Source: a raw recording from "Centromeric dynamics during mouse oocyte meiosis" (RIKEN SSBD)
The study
A collection of raw confocal time-lapses of mouse oocytes in meiosis, made to follow SUMO, PIAS ligases, Sgo2 and PP2A at centromeres, and centromeric cohesion. Sgo2 (shugoshin 2) is known as a protector of centromeric cohesion.

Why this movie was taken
It is one recording of many, following Sgo2 in a living oocyte. Left panel, fluorescence: Sgo2-SunTag in green, H2B-mCherry (chromosomes) in magenta, as a maximum projection of 10 planes 2.5 µm apart, so depth is lost and objects at different heights can overlap. Right panel: transmitted light, middle plane only. 0.085 µm per pixel, field about 30 µm, so only part of the oocyte is seen. 141 frames, about 2.1 min apart, 0 to 293.9 min; 5 are missing and black. The stage at the first frame, mouse strain and any treatment are not stated. Whole-field jumps are probably microscope re-centring. Images are smoothed, gamma 0.8, with fixed contrast per channel; a weak channel can show mostly background, and bleaching is uncorrected.
Question the movie was meant to answer (inferred): where is Sgo2 relative to the chromosomes, and do its signal and the chromosome arrangement change over time?

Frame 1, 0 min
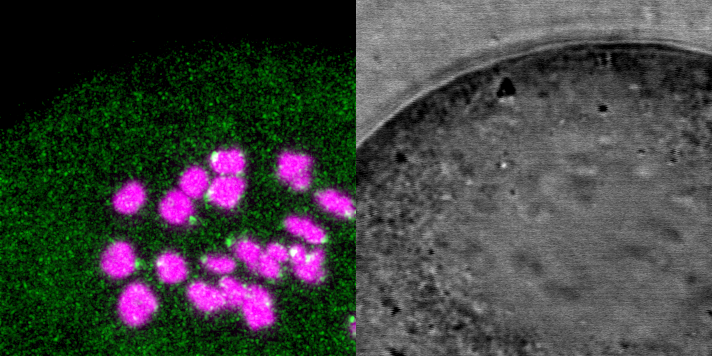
A mouse oocyte in meiosis carries chromosomes whose two rounds of separation depend on losing cohesin in steps. In meiosis I, homologues are joined as bivalents, normally 20 in mouse, by crossovers and arm cohesion. Separase cuts the arm cohesin at anaphase I, while Sgo2 brings PP2A to centromeres, keeps the cohesin subunit Rec8 dephosphorylated there, and so holds sister chromatids together until meiosis II (PMC5612927). This recording asks where Sgo2 sits on the chromosomes and whether that changes as they rearrange.

The oocyte now holds compact, mostly rounded chromosome bodies, a little under twenty distinguishable in the field, some overlapping in projection. Transmitted light shows no nuclear outline around them, only a round zone of smoother cytoplasm with fewer granules, so the nuclear envelope has broken down. The bodies are spread out rather than lined up, which fits two readings: bivalents not yet aligned in prometaphase I, or a metaphase I plate seen down the spindle axis, where each bivalent shows its rounded end and the smooth zone is the spindle in cross-section. One projected image cannot separate them.

Sgo2-SunTag concentrates in small foci, about half at the edges of the bodies and half overlying them. Mouse centromeres lie almost at chromosome ends, so these foci are probably centromeric, and a bivalent should carry two, at opposite ends; many show only one or none, perhaps because the signal is weak or because the two ends lie one above the other. The haze through the cytoplasm is probably unbound Sgo2 or free SunTag-binding antibody-GFP, if that is the fluorescent partner.

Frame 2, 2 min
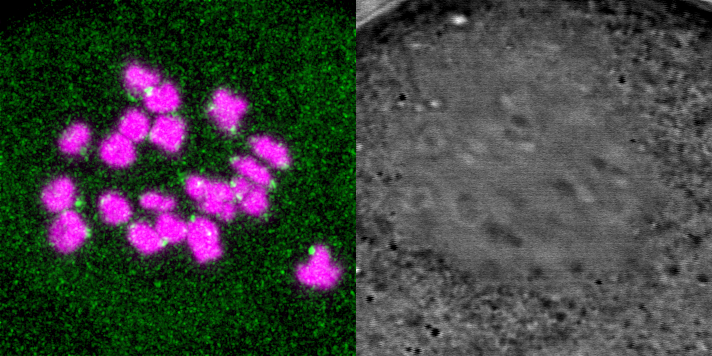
The oocyte's bivalents keep their arrangement, which is compatible with prometaphase I or with a metaphase plate viewed down the spindle axis. The microscope has re-centred, so the common shift is not chromosome movement. Against it, most bodies keep their neighbours, with local changes of about a micrometre or less; two at one side of the group have drawn closer together. Such steady spacing suggests that shared microtubules already hold most of them in place, though microtubules are not labelled.

About twenty bodies can now be separated, supporting bivalents. One extra body beside the upper pair probably entered the imaged depth. The outlying chromosome, only clipped at the field edge before, lies well apart from the rest, near the edge of the granule-poor cytoplasm occupied by most of the others. That zone may be the former nuclear region or a spindle seen in cross-section; without a microtubule marker the two cannot be told apart.

Sgo2 foci remain at chromosome margins and over the bodies. One elongated body carries a focus at each end, as expected if homologous centromeres sit at opposite ends of a bivalent lying partly on its side. Changes at individual foci could reflect rotation or depth, so they do not yet show Sgo2 loading or loss.

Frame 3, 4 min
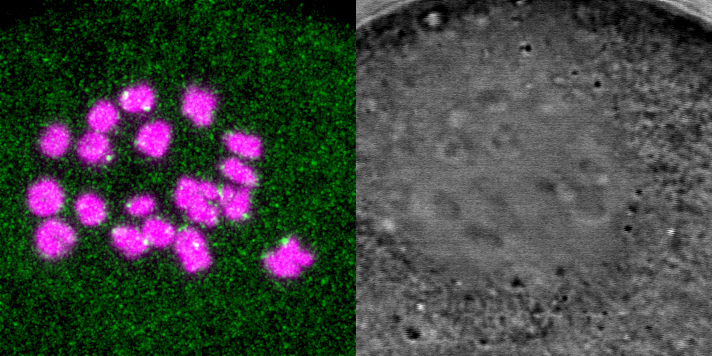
The oocyte's bivalents are moving individually by small amounts, as they do both while kinetochore attachments are being corrected and while aligned bivalents oscillate at the spindle equator. Once the shift common to all of them is set aside, the outlying chromosome has come roughly 1.5 to 2 µm nearer to the main group. This could be early congression, by dynein or motor-driven sliding along microtubules, but one interval cannot exclude the whole group rotating. Two neighbours in the upper group have moved apart by a similar distance, so the chromosomes are not simply converging.

The uppermost pair now appears as one body, probably because one partner left the imaged depth or lies over the other.

Sgo2 stays in foci on the chromosomes. The uppermost body now shows two on opposite sides, supporting a bivalent with two homologous centromeres. A small two-lobed body looks shorter, probably because it turned in depth. Overall Sgo2 signal shows no clear change.

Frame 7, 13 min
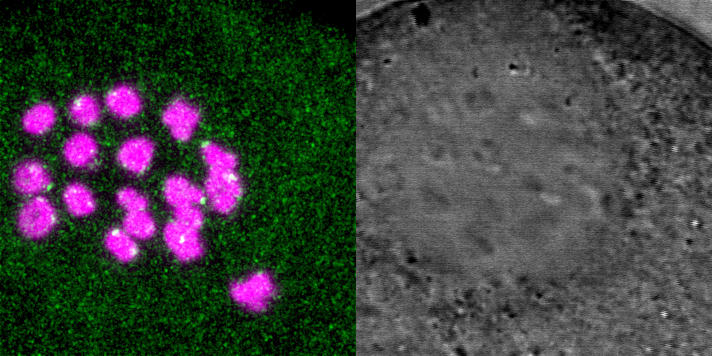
The oocyte's main group of bivalents stays spread over about the same area while single members shuffle by a micrometre or so. Unstable attachments in prometaphase would allow this, but so would the oscillation of aligned bivalents on a plate seen end-on; attachments themselves are not labelled. Relative to the group, the outlying chromosome has moved about 1.4 µm away by 6 min, drifts about a further micrometre out by 8 to 10 min, then comes back by about 1.7 µm between 10 and 13 min. This weakens my idea of early congression: the move looks more like back-and-forth motion or group rotation. Two bivalents at the far side of the group overlap around 6 to 8 min and then part, while the lower pair separates after 10 min.

Sgo2 stays on the chromosomes while the bodies turn, at their margins or over them. One bivalent clearly shows Sgo2 on opposite sides at 8 min, and a lower one does at 13 min, strengthening the two-homologous-centromeres interpretation for bivalents that lie partly on their sides. The first pair is less distinct afterwards, which probably reflects rotation or depth rather than Sgo2 release. Most bodies remain compact and rounded; if homologues are being stretched toward opposite poles, the pull must be largely along the viewing axis.

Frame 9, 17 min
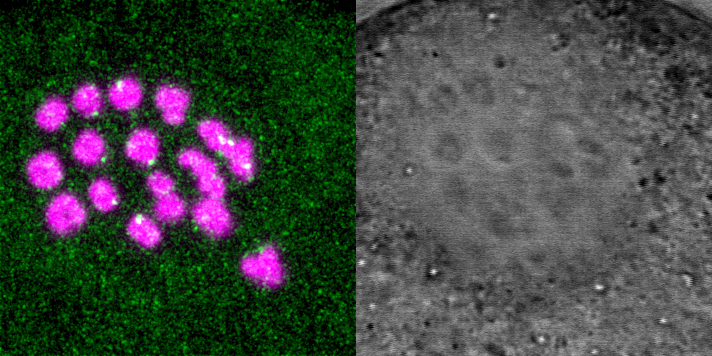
The oocyte's chromosomes now turn partly as a group, which strengthens the rotation explanation I raised for their earlier drift. Once common drift is removed, bivalents on opposite sides of the group move in opposite directions, by roughly a micrometre, while most keep their neighbours. Turning of a shared microtubule mass or cytoplasm could do this, but neither is labelled; if the spindle is being viewed down its axis, this would be rotation about that axis. The outlying chromosome departs from the pattern: relative to the others it draws away by about 1 µm by 15 min, then comes about 2 µm closer by 17 min. It is still oscillating and has not joined them.

Individual bivalents also change shape. A central one tapers at 15 min, with Sgo2 at two of its corners, and is rounder at 17 min. This may be brief microtubule pulling at the centromeres, though tilting could look the same. Other Sgo2 foci come and go without a consistent gain or loss, so Sgo2 appears to remain at centromeres.

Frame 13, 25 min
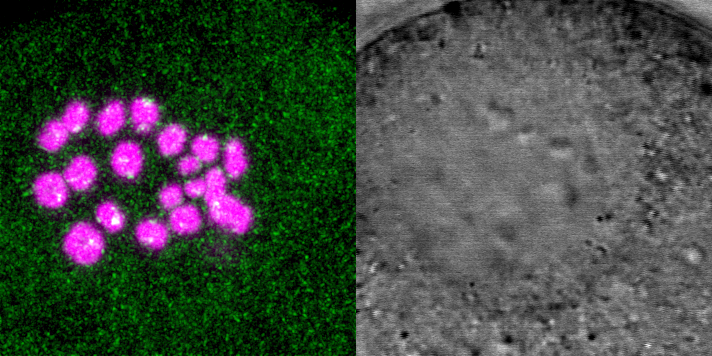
The oocyte's outlying bivalent is now being drawn to the others, so the oscillation gives way to net approach. Its centre comes from about 6 to 3.5 µm from the nearest large bivalent between 17 and 23 min, and their edges touch from 21 min. Sgo2 lies at the junction between them at 23 min, as if a centromere led the way, although the focus could be the neighbour's. Kinetochore or arm transport along microtubules could cause this late congression. By 25 min the outlier is no longer distinct, and faint chromatin below the neighbour suggests it left the imaged depth, though overlap with the enlarged neighbouring mass is possible.

Between 23 and 25 min the rest of the group rearranges quickly: the upper row and the left side shift as if turning together, and a chain of touching bivalents resolves into separate bodies. The group is now a more compact disc, without an outlier, which would suit a plate being completed and seen down the spindle axis. Most Sgo2 foci now overlie the bodies rather than their edges, as centromeres pointing toward or away from the viewer would; one upper bivalent still shows Sgo2 at opposite margins. Sgo2 shows no sustained change.

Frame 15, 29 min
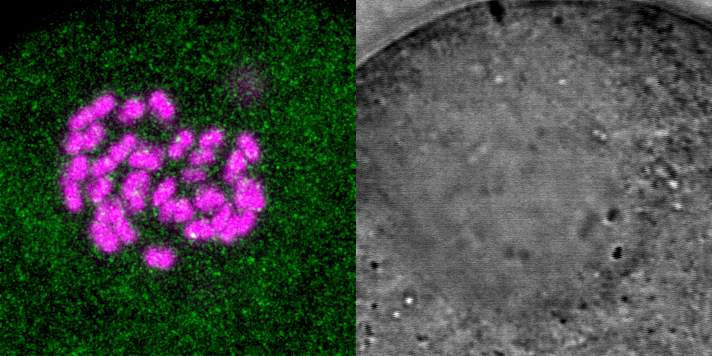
The oocyte's chromosomes now separate, probably at anaphase I. About twenty rounded bodies become elongated and notched at 27 min, then by 29 min resolve into roughly thirty or more smaller rods, several in pairs, each covering about two thirds of the area of the earlier bodies. Such near-synchronous division fits separase cutting arm cohesin across all bivalents. A depth shift could add chromosomes, but would less easily explain the shape change everywhere. No two sets have yet moved apart sideways, so the poles probably lie largely along the viewing axis, with both sets overlapping in projection.

This settles the stage before it: the spread bodies were probably bivalents on a metaphase I plate seen nearly end-on, and the granule-poor zone the spindle. In other mouse oocytes metaphase I is reached about two hours before anaphase I (PMC12436617). Meiosis II, with sister chromatids parting, is not excluded.

Sgo2 foci still mark many bodies at 27 min but are about half as many and weaker at 29 min, with one bright exception. This is probably early Sgo2 loss, although centromeres moving out of the sampled planes could add to it. A faint, blurred H2B-mCherry patch toward the cortex remains unidentified.

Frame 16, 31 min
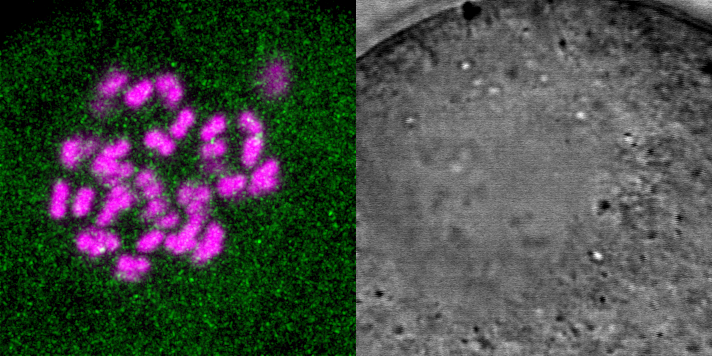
The oocyte's separated chromosomes begin to spread apart. About thirty bodies remain, now mostly distinct short rods, so the division at 29 min has persisted and is not a passing depth change. The group lengthens by about 2 µm, from roughly 17 to 19 µm, and many rods still lie side by side or end to end, as partners that recently lost arm cohesion would.

This spread, together with uneven H2B brightness that suggests rods at different depths, fits two sets moving apart along a spindle axis that is tilted rather than straight along the view, which supports anaphase I. The two sets still overlap in projection, so loss of cohesion without ordered segregation is not yet formally excluded.

Sgo2 foci remain between two neighbouring rods, at the junction of an end-to-end pair, and on a lower body. Their positions fit centromeres near rod ends, so Sgo2 loss is not complete, although most rods show none. The separate H2B patch toward the cortex is brighter and more compact, so it is probably chromatin coming nearer the imaged planes: an outlying chromosome of one set or polar body DNA are both possible.

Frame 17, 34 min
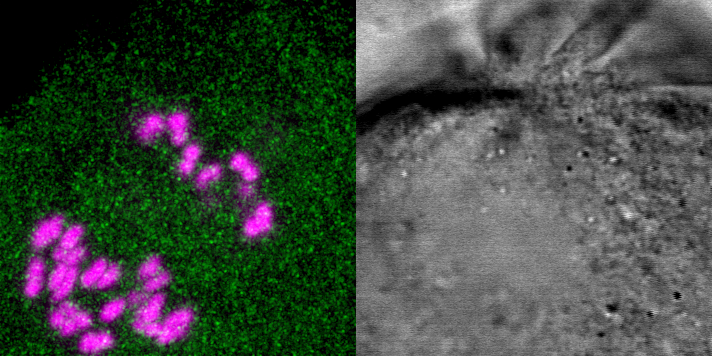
The oocyte's chromosomes now part into two groups, strong evidence for anaphase. By the end of this roughly 2 min interval their centres lie about 14 µm apart, with a band several micrometres wide between them that holds no distinct chromosome. The outer rods form a chain roughly across the direction of separation, as a set facing a pole would. Kinetochore microtubule shortening and spindle elongation probably drive this.

At the same time the cell surface over the spindle changes: the smooth arc of a few minutes ago flattens and buckles into folds just beside the band between the two sets. This is where the spindle midzone would signal the cortex to contract, so it is probably the start of cytokinesis, although the whole cell also shifts in the field.

The spindle axis lies at least partly in the image plane. Paired rods in the deeper group could be dyads still joined at centromeres, favouring anaphase I. The groups look unequal, about seven bodies against fifteen, and fewer in total; chromosomes outside the imaged volume could explain this, but missegregation is possible.

Clear Sgo2 foci have nearly disappeared from the rods, consistent with Sgo2 leaving centromeres at anaphase, though depth changes could contribute. The separate H2B patch is no longer distinct.

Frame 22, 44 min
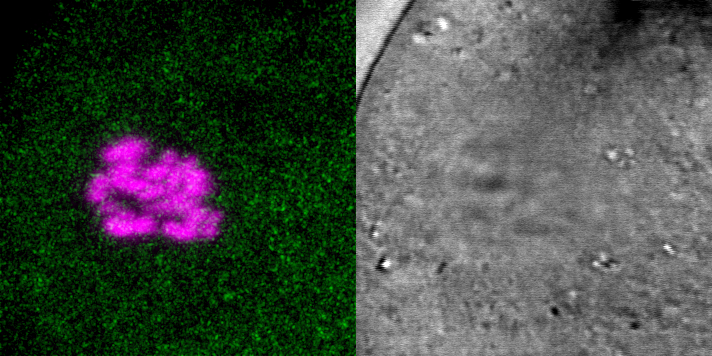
The oocyte begins to divide while it finishes separating its chromosomes. At 36 to 38 min the surface folds inward as a sharp dark notch, near the space between the two chromosome sets, as an actomyosin cleavage furrow would; the dark fold stays at the edge of the field to 44 min. Cytokinesis has therefore probably started within about 10 min of the chromosomes coming apart, although the full ring is not in view.

The set on the far side of the furrow moves a further 2–4 µm away by 36 min, when only three faint bodies remain; none is left by 38 min. It probably passed below or above the imaged planes, so the spindle axis is tilted, and the unequal counts at 34 min need not mean missegregation.

In the set still visible, the rods draw together gradually, shrinking from roughly 14 by 12 µm to 12 by 9 µm, and the gaps between them mostly close by 44 min. Kinetochore microtubules converging on a pole, plus chromosomes sticking together at mitotic exit as in other cells, could do this. H2B still shows lumpy, dense chromatin, with no sign of decondensation. No clear Sgo2 focus returns, although tight packing could hide weak ones.

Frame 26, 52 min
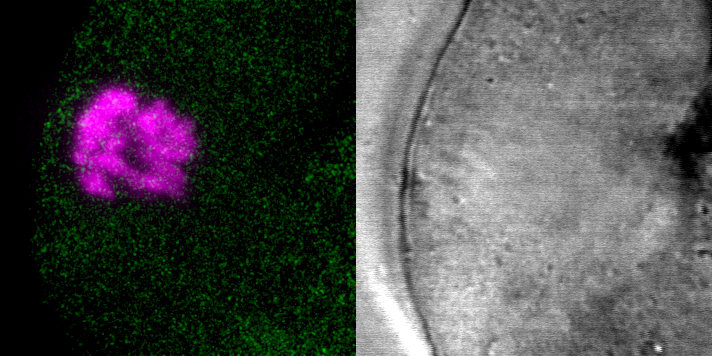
The oocyte carries its visible chromosome set toward the cell surface, with the gap falling from roughly 8 µm at 46 min to 2–2.5 µm at 52 min, most of it after 48 min. Because the gap shrinks, re-centring alone cannot explain this. Spindle elongation and cytoplasmic actin could push the set outward, as the anaphase spindle is driven into the cortex in other mouse oocytes (PMC6168559), though the surface may instead be reshaping around it, or depth changing.

The set stays about 10–11 µm across, so compaction has largely stopped. Neighbouring chromosomes merge into thick lobes by 48–50 min, then surround a dim centre at 52 min. This could be a ring around residual spindle microtubules viewed nearer its axis, but tilting is as likely. H2B remains dense, with no sign of decondensation.

On the far side, the dark infolding of the surface draws level with the chromosomes, which suits a furrow ingressing behind this set and would make its side the future polar body. Completion of cytokinesis is not shown. Sgo2 forms no convincing foci.

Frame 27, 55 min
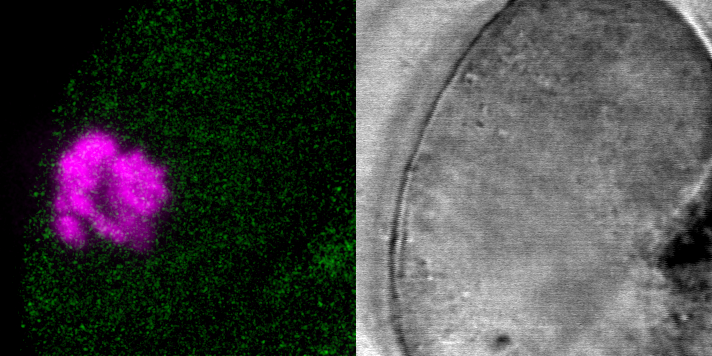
The oocyte now appears to enclose this chromosome set in a rounded lobe, which makes first polar body extrusion more likely. The near surface curves over the top of the lobe, and the opposite edge bends inward to the dark notch, as an actomyosin ring pinching off a polar body would make it do. The notch's position relative to the chromosomes changed by about 5 µm, so some of this new outline may be a focal shift. The far side of any neck is outside the field, so I cannot say cytokinesis is complete.

The chromosomes rest within about 1–1.5 µm of the cortex, so their outward movement is nearly over. The ring-like arrangement persists, making a real opening more likely than passing tilt. One chromosome lobe remains partly separate, and H2B is still dense.

Sgo2 forms no foci. Its haze is brighter on the far side of the notch than around the chromosomes, which fits the main body of the oocyte lying beyond a furrow, although thickness and depth also change how much haze is collected.

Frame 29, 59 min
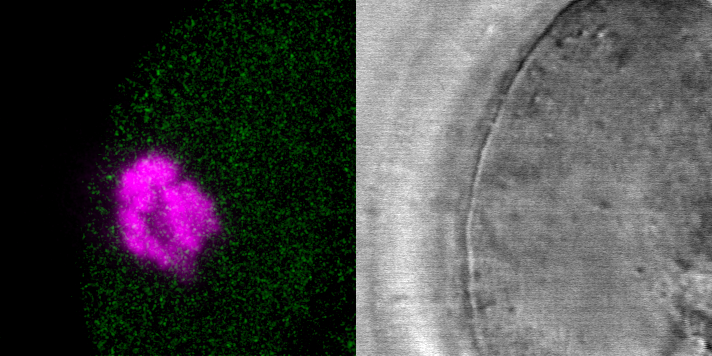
The oocyte now holds this chromosome set beside the cortex, so its outward transport seems to have ended. The large common shift is re-centring or whole-cell movement, because the surface and chromosomes travel together. The set stays about 1 µm or less from the surface, so it may be held there by residual spindle forces or the cortex.

The chromosomes are still settling against each other. The lobe that stood apart at 55 and 57 min has joined the others by 59 min, making a closed, elongated ring. Its centre looks partly filled at 57 min and open again at 59 min, which suggests a brief tilt of a lasting ring rather than collapse. H2B stays dense, with no sign of decondensation.

Sgo2 forms no foci on the packed chromosomes, though the haze could hide weak ones. The notch has largely left the field, replaced by granular material at that edge, so polar body extrusion remains likely but gains no new support.

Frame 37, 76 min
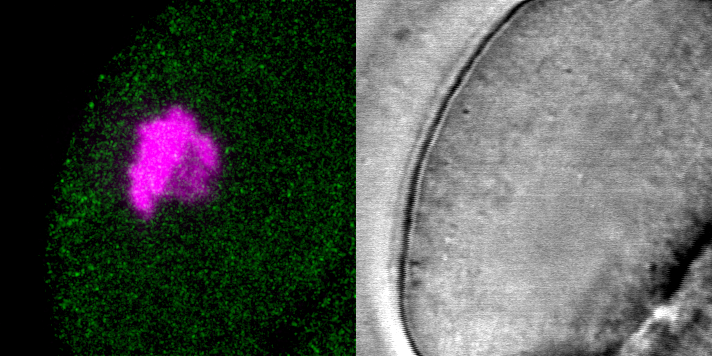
The oocyte's chromosome set comes away from the cortex, so my 59 min view that it was being held there looks wrong. It stays within a micrometre or two of the surface until 65 min, then the gap widens to about 2.5 µm by 69 min and 4 µm by 71–76 min, where it slows. The lobe may be rounding up outward while loss of spindle or cortical attachment frees the chromosomes, but rolling of the lobe could contribute.

The ring also turns or folds: its opening closes by 65 min, then a dense bar lies toward the surface with a dimmer H2B lobe behind it, probably the part sampled less well in depth. The dense bar gives no sign of general decondensation.

Opposite the cortex, a dark cleft now separates smooth cytoplasm from granular material, and Sgo2 haze is reduced nearby. This strengthens polar body extrusion, with this lobe the likelier polar body, though completed abscission is not shown. Sgo2 forms no convincing foci on the chromosomes.

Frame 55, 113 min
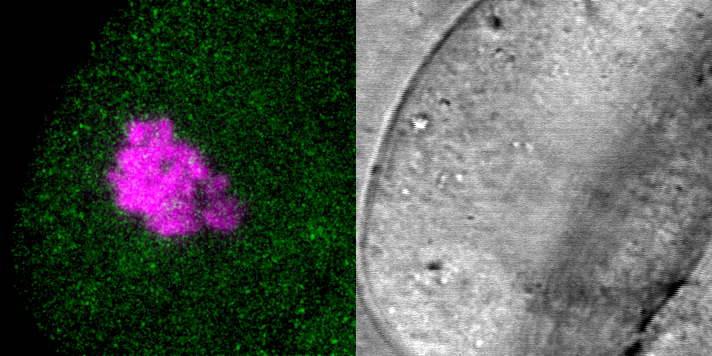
The lobe's chromosomes begin to come apart again after clustering at the end of anaphase. Until 94 min the dense bar broadens and merges with the dimmer lobe, probably by tilting, while the set moves a further 2 µm inward, to about 6 µm from the surface. Up to 101 min it stays near 10 by 10 µm; knobs and gaps then appear, most clearly by 113 min, as it spreads to about 12 by 10 µm, mainly away from the cortex. Separate knobs fit chromosomes losing their mutual adhesion as CDK1 activity rises toward meiosis II, without an intervening interphase. Partial decondensation remains possible because H2B also looks less dense, though bleaching and depth could contribute.

The lobe holding them looks more like a polar body: its outline curves around at 82 min and a thin boundary faces the granular cytoplasm by 94 min. Abscission is unproven.

Sgo2 speckles overlie the thinner chromatin at 113 min but resemble the cytoplasmic haze, so they do not establish return to centromeres.

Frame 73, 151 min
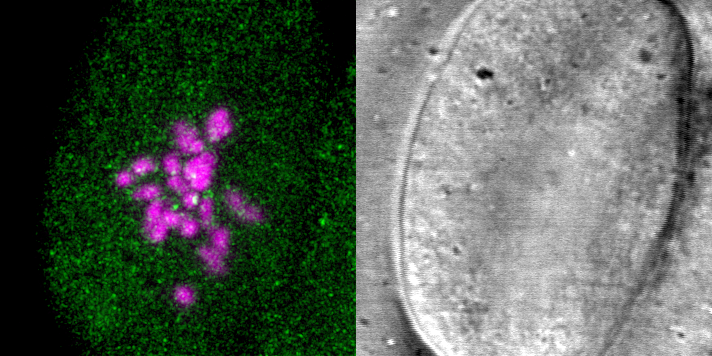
The lobe's chromosomes return to an individualised, condensed state and regain Sgo2, fitting entry into an M phase like that of meiosis II. Arms protrude from the mass by 118 to 120 min, gaps open by 126 min, and by 145 min roughly twenty compact bodies lie scattered. The group spreads to about 12 by 17 µm, with one body isolated at 151 min. No plate holds, although a bar-like row appears briefly at 132 min. This makes my suggestion of partial decondensation unlikely. The bodies are probably dyads whose surfaces stop adhering as CDK1 activity rises; newly forming microtubules may spread them.

Sgo2 foci reappear abruptly at 118 min, about 90 min after the homologues came apart, and are plentiful by 126–132 min, often where chromosomes touch, as clustered centromeres would be. Their return shows that the earlier absence was not simply bleaching. Fresh recruitment there could protect sister cohesion again. From then to 151 min the number of bright foci fluctuates between about six and sixteen, with no clear lasting loss.

The lobe's far edge now curves round, enclosing a compartment about 24 µm wide. Normal first polar bodies measure about two fifths of the oocyte's diameter across (PMC7341875), and mouse oocytes are roughly 70 µm wide, so this size is ordinary for a polar body. Abscission remains unproven.

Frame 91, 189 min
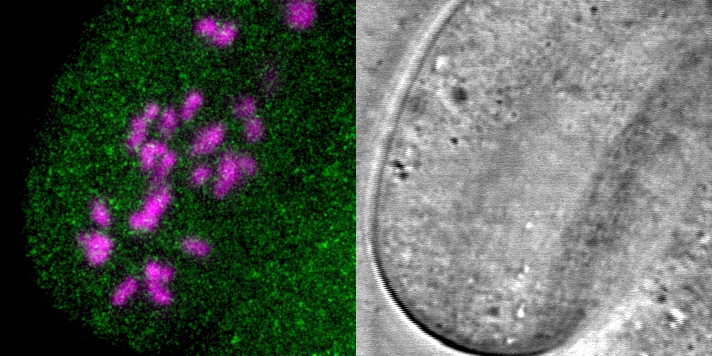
The lobe's chromosomes disperse instead of aligning, suggesting that no bipolar spindle is gathering them. The group changes little in extent until 170 min, then stretches to about 22 µm long at 176 min and 25 µm at 189 min, partly as bodies appear at its far end, which depth change could expose. A chain of chromatin thins at 183 min and parts by 189 min, so neighbours are still being pulled or drifting apart. Weak microtubule attachments would allow this, and such scattering suits polar body chromosomes.

Several bodies now look like short rods. One side-by-side pair carries Sgo2 near one shared end at 164–176 min, as a dyad joined at its centromeres would. About twenty to twenty-five bodies are distinguishable by 189 min, so some sisters may have separated early, although uneven depth and overlap make the count uncertain.

Sgo2 foci are bright at chromosome junctions at 157–164 min and still present at 187 min, but almost gone at 189 min. Sgo2 loss could weaken cohesion, but so sudden a drop may also be depth, and bleaching could contribute.

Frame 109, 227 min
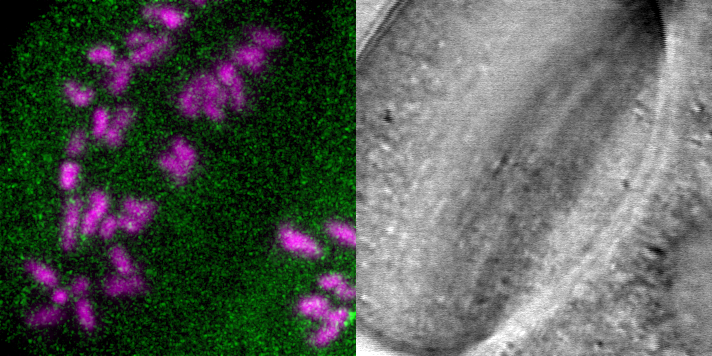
The lobe now looks like a separate cell, because a second chromosome set comes into view in the granular cytoplasm across the boundary. Its chromatin first touches the field edge from about 195 min; two bodies are in view by 208–214 min and about six rods by 227 min, roughly 5–8 µm beyond the boundary; re-centring explains at least part of their arrival. They are probably the sister set from anaphase I, retained by the oocyte. The boundary is continuous across the plane and meets a cleft at one end, strengthening cytokinesis, though a small bridge elsewhere could persist.

The lobe's chromosomes keep scattering, over almost 30 µm. Between 202 and 214 min about twenty-five to thirty bodies can be separated, many slim rods, which exceeds twenty dyads, so some sister chromatids have probably come apart, though splayed arms could be counted twice. By 227 min a loose column near the surface stands several micrometres from a cluster nearer the boundary. Without a shared axis, weak or absent spindle forces fit better than anaphase II.

Sgo2 appears at chromosome junctions in the lobe for one frame around 208 min and is otherwise scarce, while a bright focus marks the other set, whose cytoplasm is also clearly brighter in Sgo2 haze than the lobe. A limited Sgo2 supply in the lobe is possible, although the newly imaged set may simply be less bleached.

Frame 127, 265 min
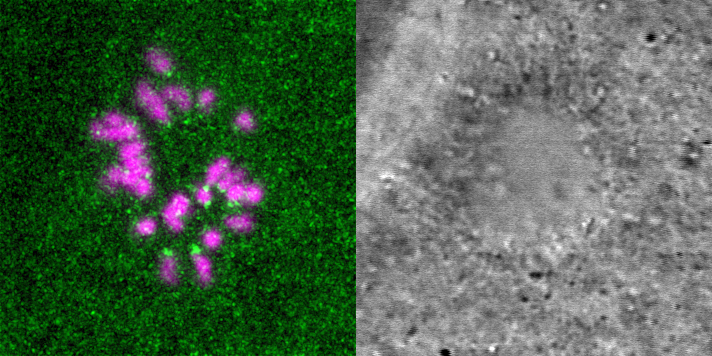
The oocyte's retained set now looks like it is in prometaphase of meiosis II. Twenty or more compact bodies and short rods, roughly the number expected for dyads, surround a round, granule-free zone about 10–11 µm wide, probably a forming spindle that excludes organelles. Several bodies still overlie it at 252 min. By 258–265 min an opening separates a column on one side from a cluster on the other, and the set lengthens from about 16 to 20 µm. Microtubules pushing arms outward could produce such a ring, but no plate or clear bipolar axis forms.

Sgo2 stays at rod ends and junctions. Many foci face inward, and at 265 min two neighbouring rods carry it at their inner ends, as centromeres held by central microtubules would. Around 233–239 min the lobe shows weaker haze and few foci beside this set, which favours unequal Sgo2 supply, though the lobe's longer exposure to bleaching could contribute. The lobe's chromosomes then leave the field through re-centring.

